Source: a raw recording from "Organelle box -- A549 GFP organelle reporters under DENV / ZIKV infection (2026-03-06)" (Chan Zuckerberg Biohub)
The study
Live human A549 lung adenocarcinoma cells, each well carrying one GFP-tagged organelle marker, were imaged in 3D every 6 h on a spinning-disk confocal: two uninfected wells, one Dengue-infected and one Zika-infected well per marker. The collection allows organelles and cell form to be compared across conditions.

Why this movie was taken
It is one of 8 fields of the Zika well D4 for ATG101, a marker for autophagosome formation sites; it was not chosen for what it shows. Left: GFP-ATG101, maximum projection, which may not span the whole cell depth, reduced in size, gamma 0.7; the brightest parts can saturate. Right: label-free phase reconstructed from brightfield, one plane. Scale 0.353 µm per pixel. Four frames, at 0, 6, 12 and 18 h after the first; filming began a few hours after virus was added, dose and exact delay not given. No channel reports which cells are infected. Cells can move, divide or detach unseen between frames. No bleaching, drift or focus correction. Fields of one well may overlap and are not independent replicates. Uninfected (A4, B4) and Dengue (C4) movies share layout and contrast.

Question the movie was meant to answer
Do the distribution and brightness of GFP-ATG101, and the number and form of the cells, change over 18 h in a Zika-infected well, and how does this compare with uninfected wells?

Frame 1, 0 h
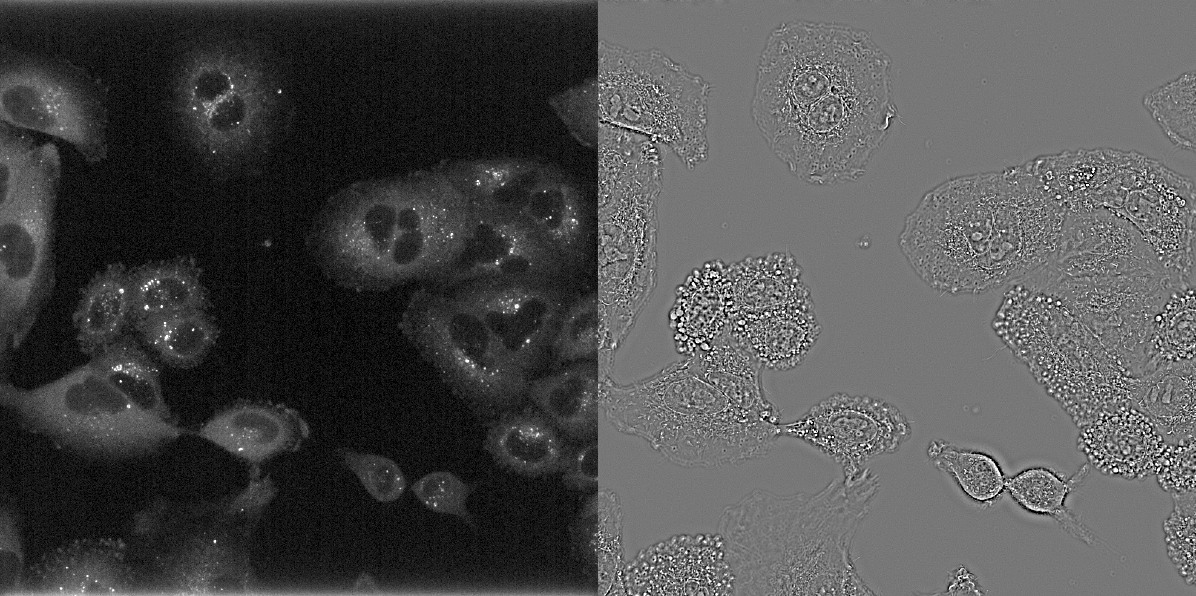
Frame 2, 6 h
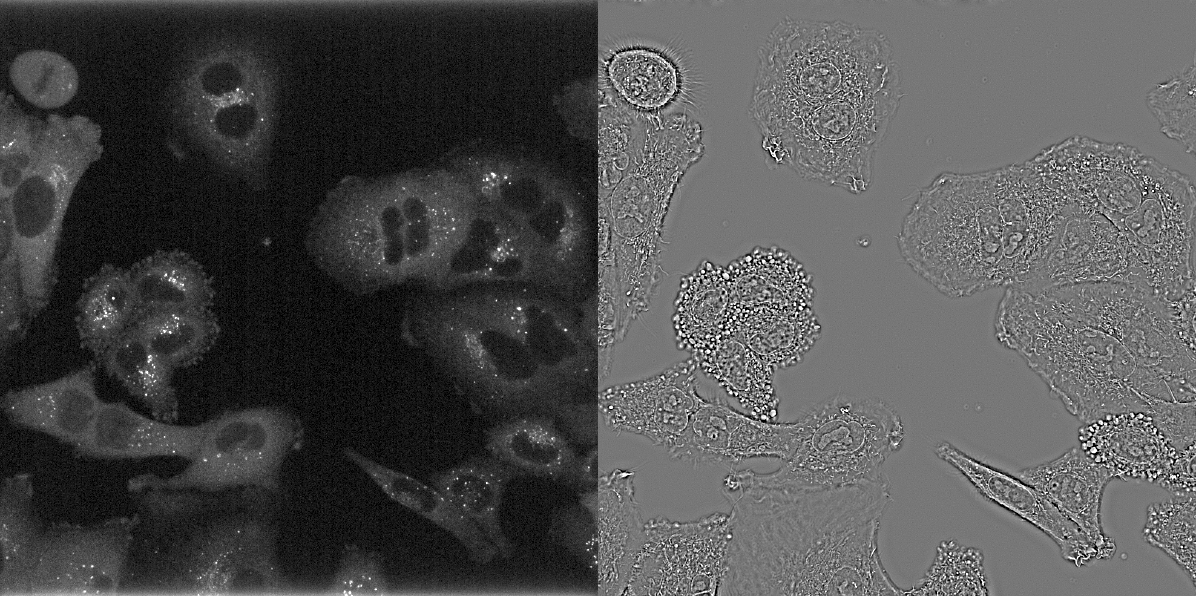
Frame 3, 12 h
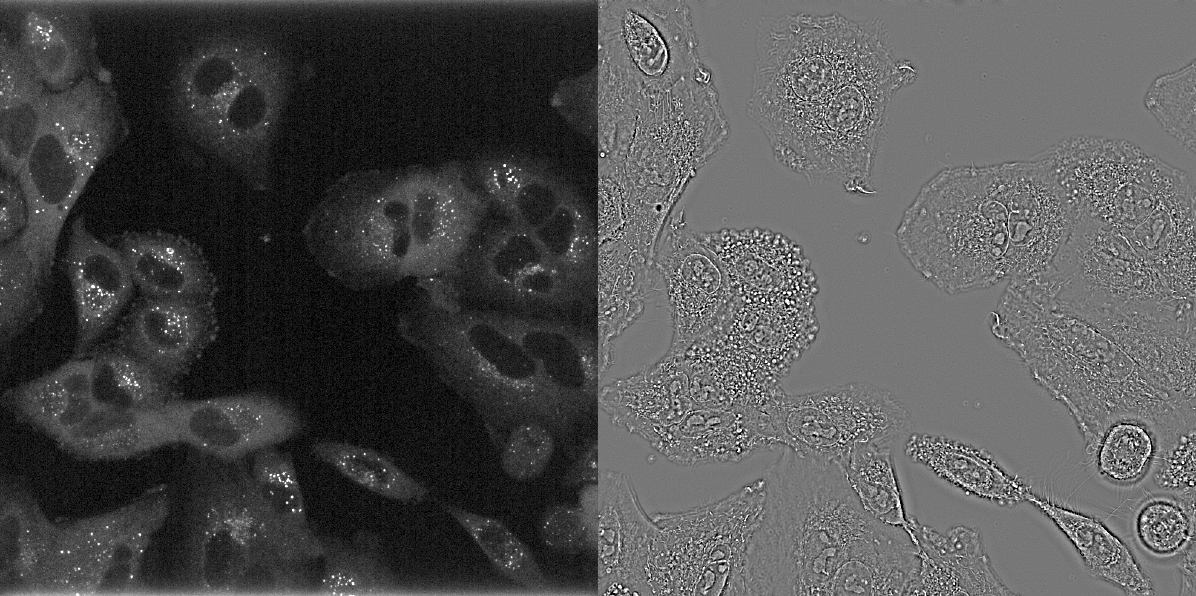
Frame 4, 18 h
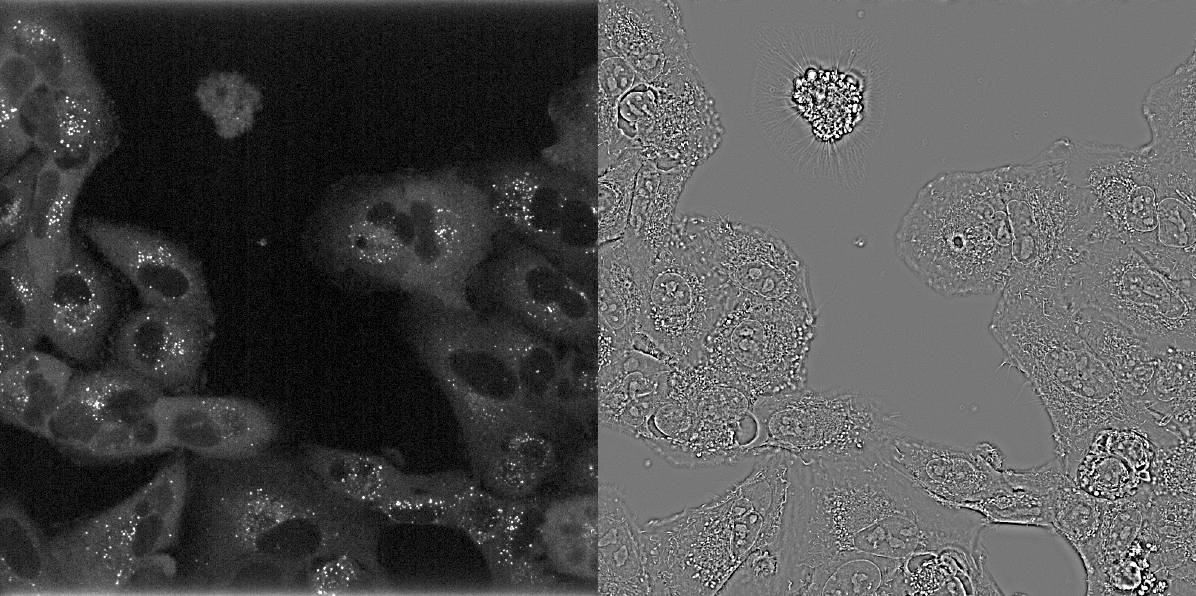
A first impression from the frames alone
Crescent-shaped ATG101-poor gaps surround nucleus-bearing bodies at 18 h. Seen: smooth dark crescents curve around bodies that contain nuclei, with matching arcs in the phase plane, and they are prominent only in the last frame. Inference: a cell partly engulfed or overgrown by its neighbour fits better than an ER-derived vacuole, because the gap encloses a nucleated body. Known: in entosis LC3 can be placed on the engulfing vacuole without the ULK complex, so an absence of ATG101 would be expected; no ATG101 rim is visible on these gaps. Cell overlap occurs in uninfected fields too, so a link with Zika is only a suggestion.

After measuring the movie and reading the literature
Dark crescents beside nuclei in one Zika field
In one Zika-exposed field, three cell bodies had smooth dark crescents beside their nuclei at 18 h only; whether these are vacuoles inside a cell, a cell tucked into its neighbour, or plain gaps between cells could not be tested, and a link with Zika is not shown.

What is missing comes first. There was no z-stack and no membrane, ER or infection marker, so the test that would tell a vacuole from an engulfed cell or an open gap could not be run. Independent fields do not repeat the finding: 0 of 4, one of them from the same Zika well.

What is seen is real. At 18 h, 3 cell bodies in this one field have smooth crescents or lunes beside their nuclei, low in GFP-ATG101 and outlined in the phase plane. GFP in the main-field gaps is 0.056-0.087, against about 0.20-0.25 in outer cytoplasm and 0.02 in open medium. At the same places 6 h earlier GFP was 0.098-0.223, though cells move. The bottom-edge body is seen again, whole, in ZIKV_5, which overlaps this field and is not a repeat.

Only that body, 1 of 3, looks ringed. The upper-left core runs on to a free edge, and the pair has gaps at two ends. GFP is a projection and phase one plane: neither is likely to have invented the gaps, but they can make an open space look closed or hide a lid.

I favour vacuoles within single stressed cells, at about 40%: the lumens are lobed and lie on nuclei, and what looks like the same ZIKV_5 cell lacked them 6 h before with the same layout. A cell in or under its neighbour is close behind, at about 33%. In the pair the core is half as bright as the cytoplasm outside, which counts against one cell. The same comparison is inconsistent at the upper-left site and fails in the ZIKV_5 body. Plain gaps are about 25%; I raised this because haze beside bright edges reaches the GFP level of the gaps.

The missing ATG101 rim settles nothing. LC3 lipidation in entosis is independent of the ULK1 complex, but any vacuole or pocket of medium would also lack a rim.

No cause is shown. More dark arcs were counted in Zika fields (58-86) than in the others (36-53), but these are mainly edges and dying cells at uncontrolled density. The scoring was only partly blind, and it recovered all 3 known bodies.

The nearest work I opened is a review of Zika-induced ER vacuolation, followed by mitotic entosis in uninfected adherent cells. What is left as new is a local description. The archive's z-stacks and its ATP1B3 plasma-membrane wells would be the cheapest next tests.

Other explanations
1. Cell-in-cell or partial overgrowth, about 33%. For: one ringed body; core dimmer than outer cytoplasm in the pair; a mitotic cell at 6 h and a compact rounded-edged cell at 12 h lie at the upper-left site. Against: no full boundary at 2 of 3 sites; upper-left core reads 0.112 or 0.204 by spot; ZIKV_5 core 0.095 is not dimmer than its surroundings, 0.061-0.084, though it includes granules. 
2. Retraction or medium-filled gaps between stacked or side-by-side cells, about 25% (raised after checking haze). For: jagged gaps between nuclei in ZIKV_5, dark boundary arcs in all fields including uninfected; haze can explain gap GFP above medium level. Against: smooth outlines directly on nuclei. 
3. Projection or display artefact, about 2% for the gaps themselves: phase is one plane and GFP a projection, yet both show the outlines, and one body is seen in two fields. But the projection can make a space look enclosed, or hide a thin lid above or below it; enclosure is therefore not established. 
4. Absent ATG101 rim as a sign of entosis: not diagnostic. A vacuole of any origin or a pocket of medium would also lack a rim.

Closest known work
Nearest opened: PMC6971992, a review of Zika and the ER, which summarises Monel et al. 2017 (not opened; not found by search): extensive ER-derived vacuoles and paraptosis-like death. Same: late fluid vacuoles in Zika-exposed cells. Differs: no match for A549, no crescents on nuclei in the passages read. 
PMC5505699 (opened): mitosis-driven entosis in adherent epithelial and some cancer lines without infection. Same: adherent cell-in-cell. Differs: no match for A549, no virus. 
PMC8534218 (opened): classes of cell-in-cell structures; giant vacuole and crescent host nucleus in entosis. Differs: no Zika in the passages read. 
PMC5813257 (opened): LC3 lipidation in entosis and similar events is independent of the ULK1 complex; supports the first reader's premise, not the diagnosis. 
PMC7290589 (opened): Zika in A549; vacuolation matched only in a cited title. 
PMC5583673 (opened): Zika in kidney cells; no match for vacuol- or A549. 
Abstracts only: PMC9555206 and PMC7697661 (vacuoles in Zika-infected neural progenitors); PMC9267113 (drug-induced macropinosome vacuoles in A549). 
Left as new: only the local description of 3 bodies; no new mechanism.

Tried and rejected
Core-versus-outer GFP as a two-cell test: favours two cells in the pair, inconsistent at the upper-left site and not supported in the ZIKV_5 body; rejected as decisive. 
Gap GFP above open medium as evidence against open gaps: withdrawn, since haze near bright edges reaches the same level; the wider haze measurement gave no output. 
Counts of dark phase arcs at 18 h: 86 main, 84 ZIKV_5, 58 ZIKV_8, 53 DENV_3, 51 uninfected2_0, 36 uninfected1_4. The order would suit a Zika effect, but most are free edges and dying cells, density is uncontrolled, and two fields overlap; not used. 
ZIKV_5 as an independent repeat: rejected by registration. 
First shuffled montage failed on a script error and was rerun.

